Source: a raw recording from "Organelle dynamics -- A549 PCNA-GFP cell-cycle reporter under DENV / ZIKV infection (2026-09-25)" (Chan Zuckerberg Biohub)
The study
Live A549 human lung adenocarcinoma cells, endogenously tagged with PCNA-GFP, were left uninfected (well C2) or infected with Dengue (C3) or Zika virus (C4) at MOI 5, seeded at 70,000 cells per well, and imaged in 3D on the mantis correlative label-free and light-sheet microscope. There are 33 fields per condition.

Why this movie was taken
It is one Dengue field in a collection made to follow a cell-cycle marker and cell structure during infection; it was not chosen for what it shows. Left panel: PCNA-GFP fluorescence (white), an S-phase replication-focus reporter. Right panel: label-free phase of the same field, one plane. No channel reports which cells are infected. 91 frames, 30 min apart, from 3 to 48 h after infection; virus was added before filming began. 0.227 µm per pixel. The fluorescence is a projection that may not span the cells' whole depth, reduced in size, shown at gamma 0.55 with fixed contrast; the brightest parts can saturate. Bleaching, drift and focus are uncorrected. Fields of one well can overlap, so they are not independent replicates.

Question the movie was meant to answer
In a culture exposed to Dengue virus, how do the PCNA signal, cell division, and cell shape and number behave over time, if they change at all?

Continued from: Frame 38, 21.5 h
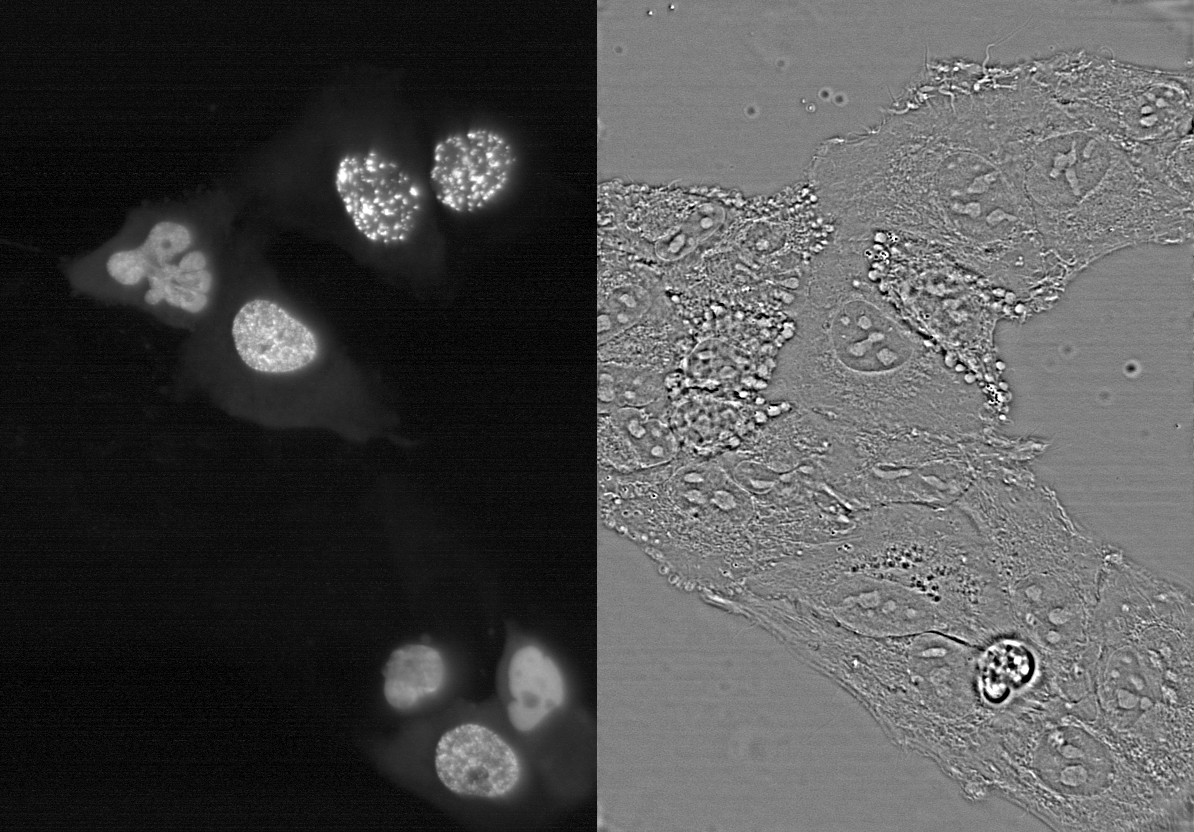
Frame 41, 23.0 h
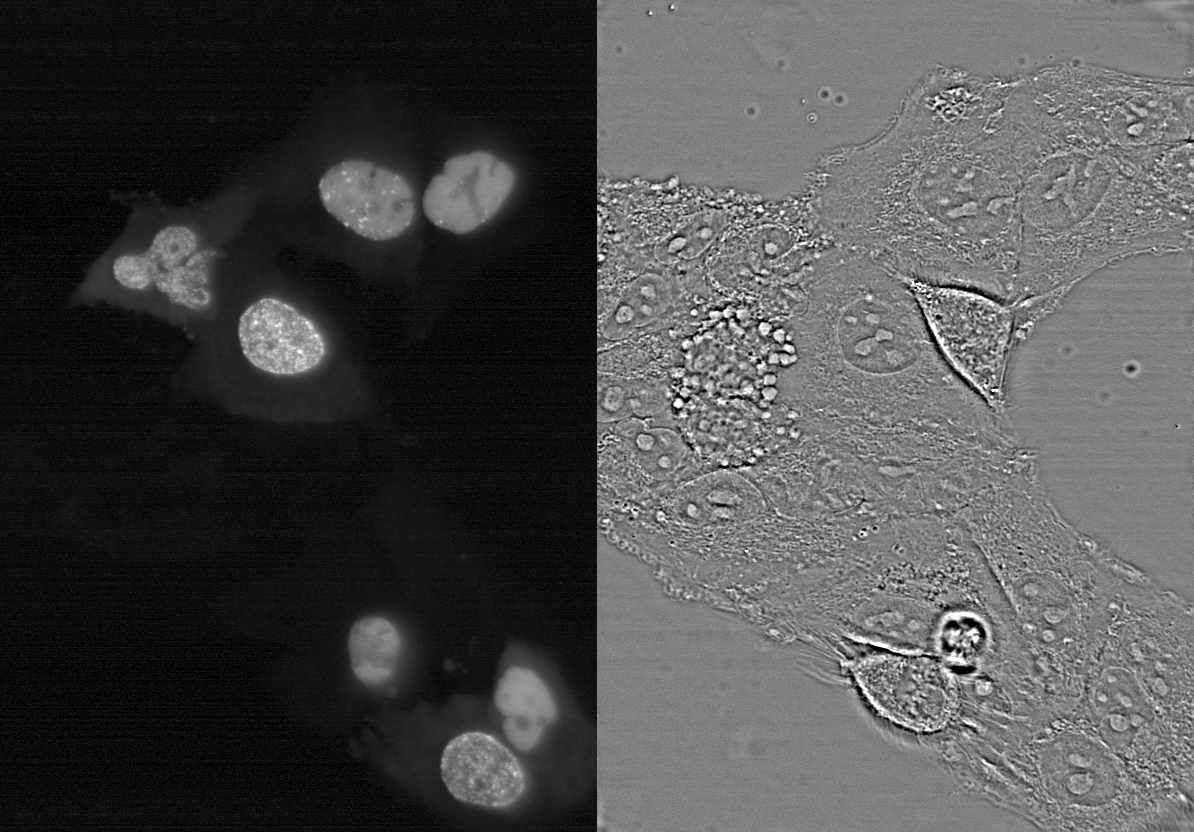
Both upper cells approach or reach the end of S phase, so their replication was not blocked. As late DNA is copied, PCNA unloads within about 30 min in each: the left nucleus loses most bright foci by 22.0 h, the right by 22.5 h. The right nucleus is then even, fitting G2 after about 16 h of S phase, close to the 14 to 15 h of uninfected cells in this experiment. The left, replicating since 3 h, still holds several bright foci on an even background after at least 19 h, so its S phase is long and perhaps unfinished.

The lobed daughter's PCNA turns grainy and rimmed again, which argues against a finished S phase; replication probably paused or became hard to resolve. Its sister shows a stronger rim, fitting mid S.

The dying daughter becomes smoother, still holding PCNA beside small PCNA-bearing bodies, probably apoptotic fragments. An untagged cell beside it, its nucleoli fading by 22.5 h, abruptly rounds on retraction fibres at 23.0 h, probably entering mitosis. The long-contracted neighbour loses its blebs and becomes compact, for unclear reasons. The left blebbing mass has not flattened, but a boundary still divides it into two cells.

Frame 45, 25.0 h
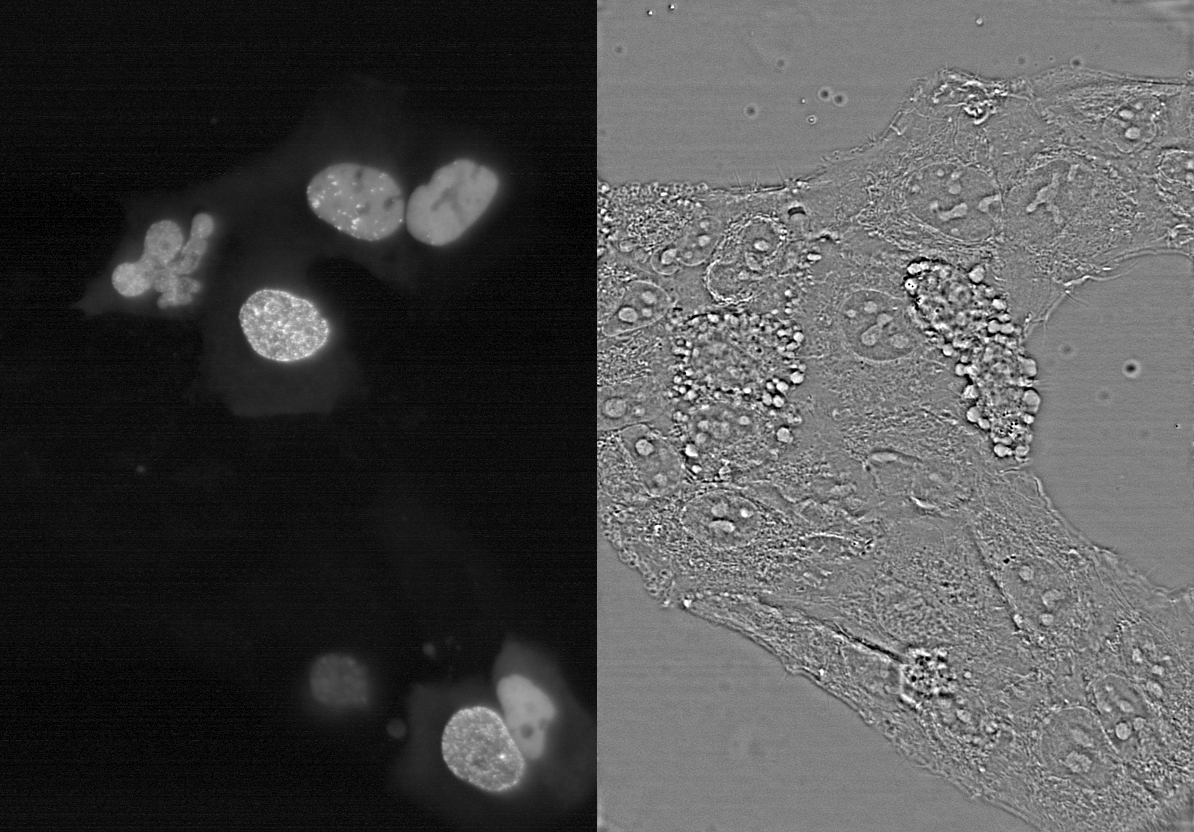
The dying daughter probably loses its membrane barrier, turning apoptosis into secondary necrosis. It swells into large lobes at 24.5 h, then its PCNA signal drops sharply by 25.0 h as the phase-bright body becomes a low-contrast granular remnant, fitting leakage of contents about 6.5 h after violent blebbing began. Its sister keeps even PCNA without foci, probably a prolonged G1.

The long-contracted neighbour of the central daughter becomes a smooth sphere at 23.5 h and two joined, blebbing bodies by 24.0 h, so its compaction was probably mitotic entry. The untagged cell beside the corpse probably divides too: by 23.5 h two adjacent areas with blebs along their free edges are respreading where one rounded body lay, as in the tagged daughters, and both are flat by 24.0 h. So cells still divide in this exposed culture at about 24 h.

The left upper nucleus keeps several bright foci, either the last replication sites or repair. Its right neighbour is even, fitting G2. The lobed nucleus again loses its graininess while its sister stays in mid S, so their replication has diverged.

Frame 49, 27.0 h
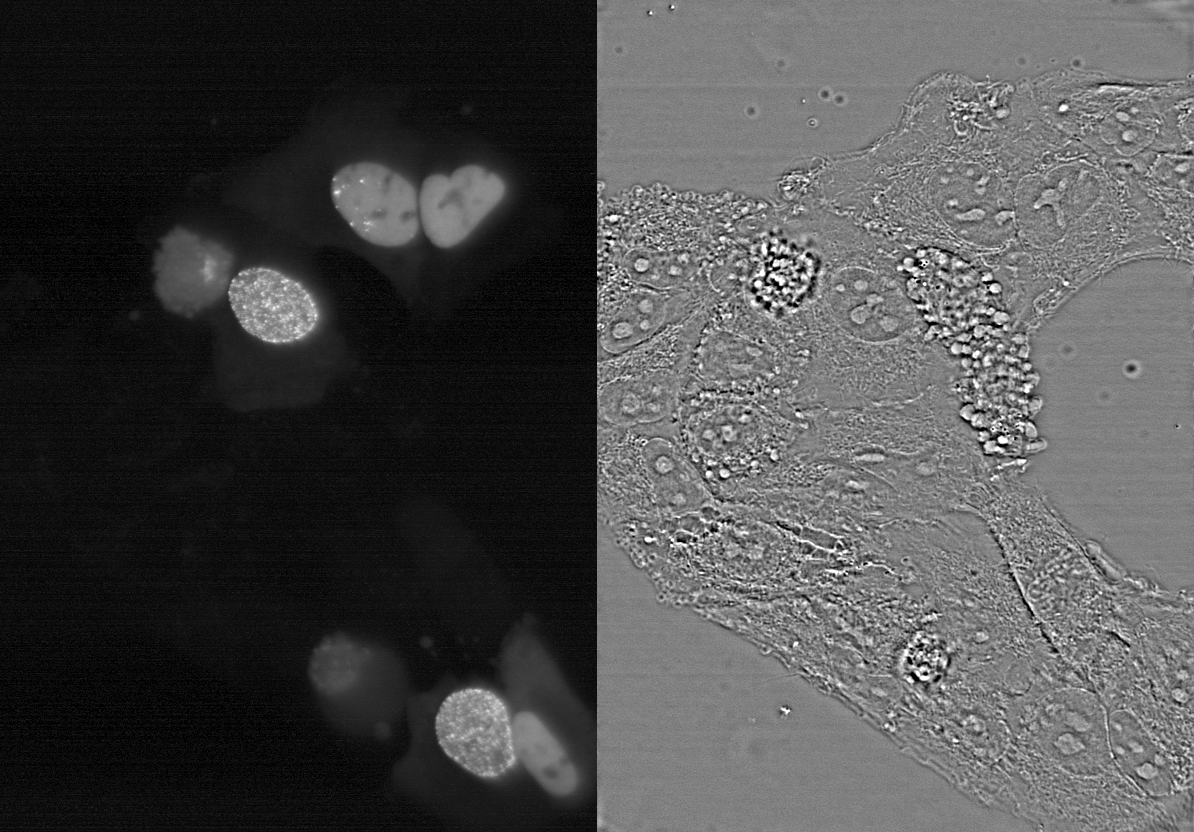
The lobed central daughter probably dies by apoptosis, making it the second tagged cell lost after a faulty mitotic exit. Its lobes and nucleolar gaps are intact at 25.5 h, but by 26.0 h the cell has contracted into a blebbing body filled with PCNA, with only a patch still concentrated. It then shrinks further without dividing, which argues against mitosis. A missegregation defect followed by failed replication could explain this; Dengue may contribute. Its normally shaped sister still replicates.

The earlier corpse pushes out one large membrane balloon at 25.5 h, and this still holds dilute PCNA at 27.0 h, so its contents have leaked only in part. The fainter disc beside it at 25.5 h is a different, barely labelled living cell, the one that carried a vacuole cluster. Its nucleoli fade by 25.0 h, it rounds on long retraction fibres at 25.5 h and is flat again by 26.0 h, probably a mitosis.

The left blebbing mass flattens into two neighbouring cells with visible nucleoli, strongly supporting division. The right-hand blebbing pair has not respread.

The right upper nucleus has stayed even for about 4.5 h, a longer G2 than in the first two divisions; its left neighbour still keeps clustered bright foci.

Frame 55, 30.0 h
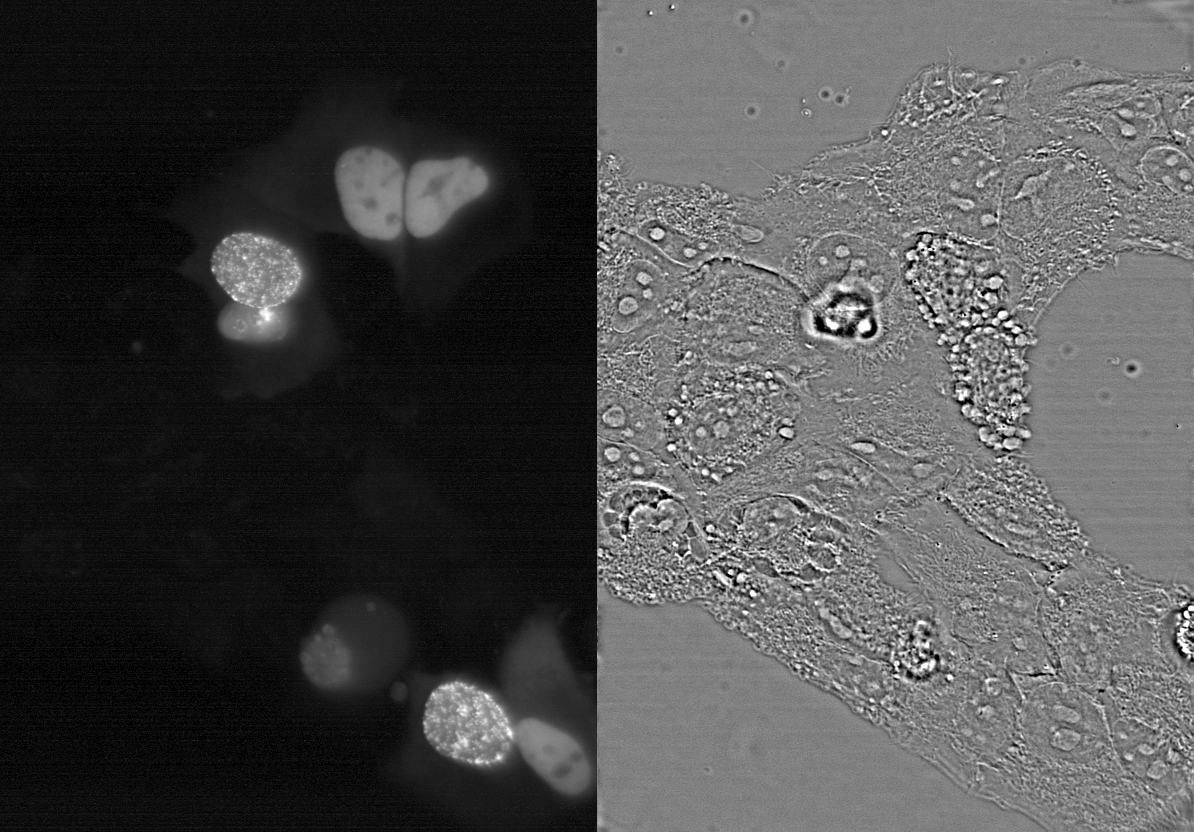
The left upper nucleus probably finishes S phase at last. Its clustered bright foci are almost gone within 30 min, by 27.5 h, and its even PCNA with nucleolar gaps fits G2. If those foci were replicating DNA, S phase lasted at least 24 h, well beyond the 14 to 15 h of uninfected cells in this experiment. Its right neighbour has stayed even for about 7.5 h without mitosis, an increasingly prolonged G2.

The lobed daughter's death is now well supported: it balloons by 27.5 to 28.0 h, then condenses into a compact, refractile body pressed against its sister's nucleus. The sister may be engulfing it, but overlap could look the same. The sister still replicates after about 15 h, and the lower tagged nucleus now has larger, brighter foci, suggesting later S phase.

Division persists in two untagged cells. One at the lower left rounds on retraction fibres at 27.5 h, becomes two rounded daughters by 28.0 h and then respreads. One near the right edge loses its nucleoli at 27.0 h, is two rounding bodies at 27.5 h and has respread as two nucleated cells by 28.5 h. Close by, another cell at the field edge becomes a large, blebbing body by 29.0 h and does not respread, a possible death. The right-hand blebbing pair separates further, supporting division, but still fails to flatten.

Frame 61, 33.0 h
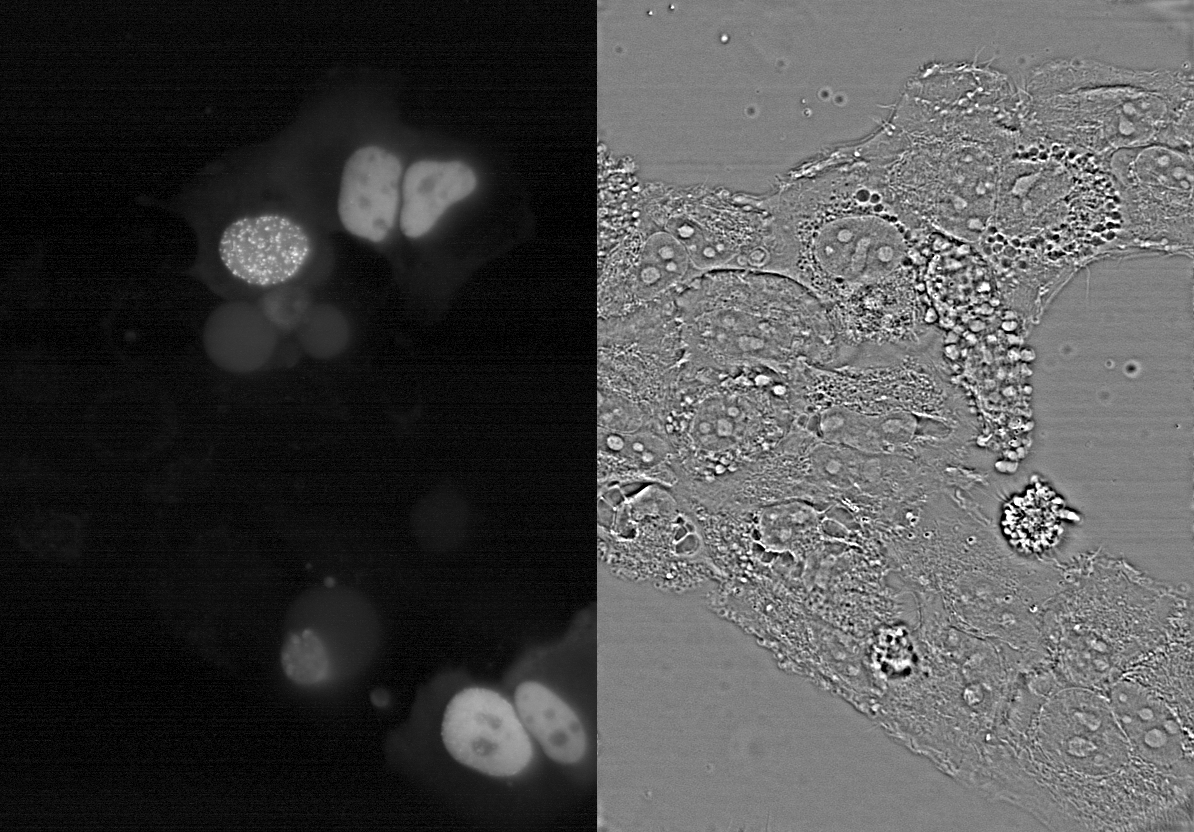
The lower tagged cell finishes S phase: dense foci at 30.0 h give way to even PCNA with nucleolar gaps by 30.5 h, about 15.5 h after replication began, close to uninfected cells. Its abrupt clamp release fits G2 entry. Both upper nuclei remain even, the right for about 10.5 h, so their block or delay before mitosis lengthens; uninfected tagged cells followed here spend about 2 to 4.5 h in G2.

The lobed daughter's corpse passes into probable secondary necrosis. Between 30.5 and 31.0 h its refractile body becomes smooth balloons holding dilute PCNA, which then swell, fitting water entry through failing ion control. Their free expansion weakens the engulfment idea. Its sister still replicates after about 18 h.

Dark, probably fluid-filled vacuoles build up around the right upper nucleus from about 31 h, in the recently divided lower-left cells, and around the replicating sister by 33.0 h. Swollen endosomes or ER could explain them. Clusters of small vacuoles also occur in uninfected fields, so infection is not required.

An elongated, barely labelled cell detaches into a blebbing sphere by 32.0 to 32.5 h, with no daughters yet, so mitosis and apoptosis both remain possible.

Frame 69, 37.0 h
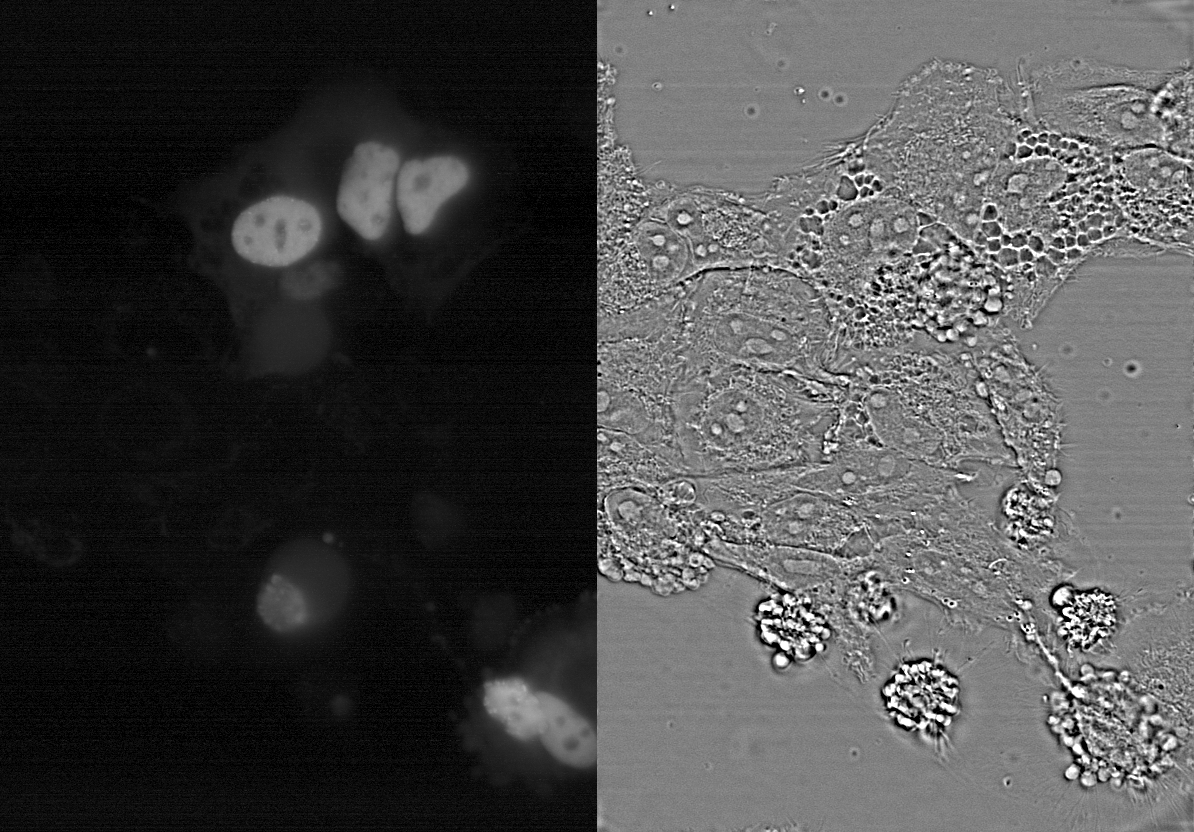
Contraction and probable death spread through the sheet between 35.5 and 37.0 h. Cells along the lower margin withdraw and round into blebbing bodies on retraction fibres, exposing bare substrate. One isolated sphere seen at 35.0 h condenses without dividing, and the earlier detached sphere still shows no daughters, favouring apoptosis for both. The larger-nucleus lower tagged cell collapses within 30 min by 37.0 h; its nucleus is shrunken and lumpy but retains PCNA, fitting early apoptosis better than mitosis.

The normally shaped central daughter finishes S phase: foci dwindle to a few larger ones by 35.5 h, and PCNA is even by 36.5 h, about 21 h after replication began. Both upper nuclei stay even, the right for about 14.5 h.

Vacuoles around these nuclei swell into packed foam. Flaviviruses can vacuolate ER in other cells, but infection is not marked here. One right-hand blebbing cell finally flattens by 33.5 h, so recovery remains possible.

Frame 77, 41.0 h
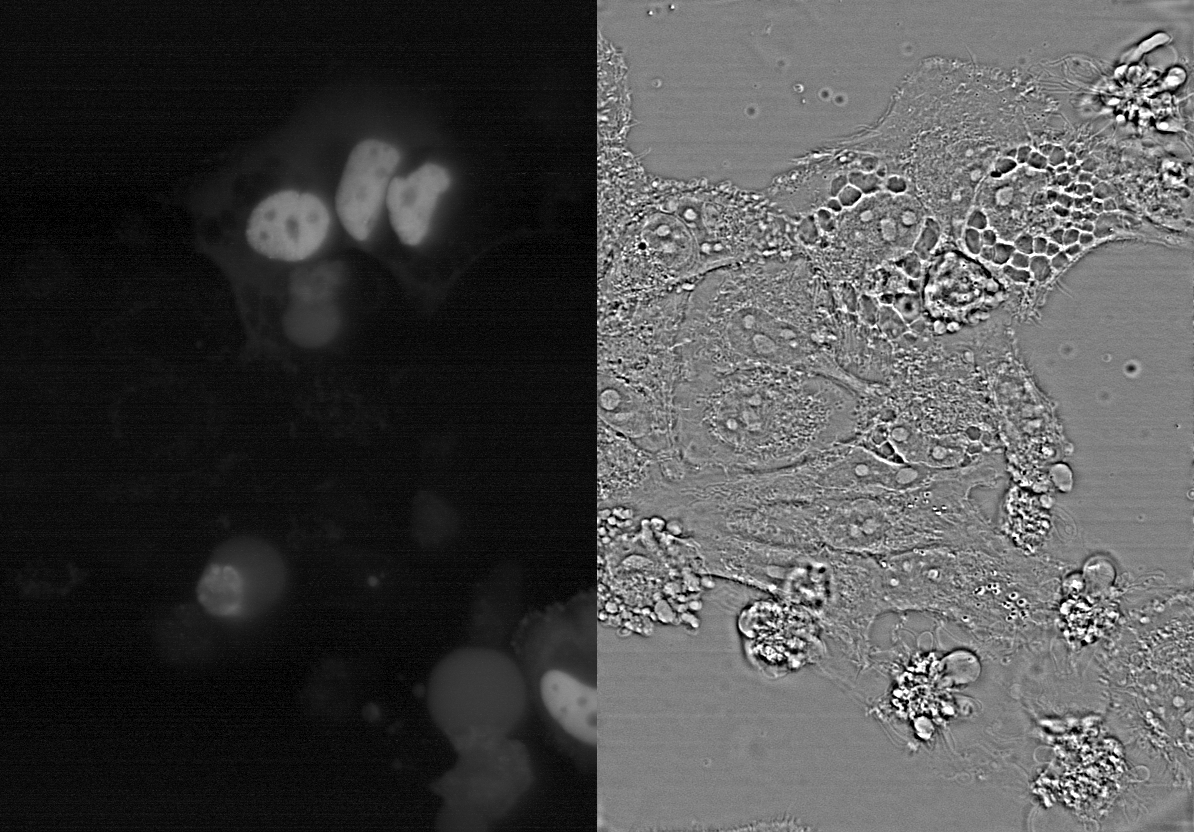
The lower tagged cell's collapse proves to be apoptosis followed by probable secondary necrosis. By 37.5 h its lumpy nucleus has split into bright PCNA-filled globules, fitting nuclear fragmentation rather than mitosis. By 39.0 h these are gone and dim, even PCNA fills a swelling body, so internal membranes have probably failed; by 40.5 h a smooth, dilute balloon bulges out, fitting water entry. The adjacent tagged cell keeps an intact nucleus with even PCNA.

The rounded cells along the lower margin neither divide nor respread in 4 h, and some push out large smooth blebs, strengthening the case for death. Another untagged cell, at the upper right edge, contracts abruptly into a blebbing body by 39.5 h.

The upper three tagged nuclei stay even, the right one now for about 18.5 h, without mitosis. Around them, small vacuoles give way to fewer, larger ones, probably by swelling and fusion. Such cells remain flat and attached, so severe vacuolation does not immediately kill; Dengue could cause it, but infection is unmarked.

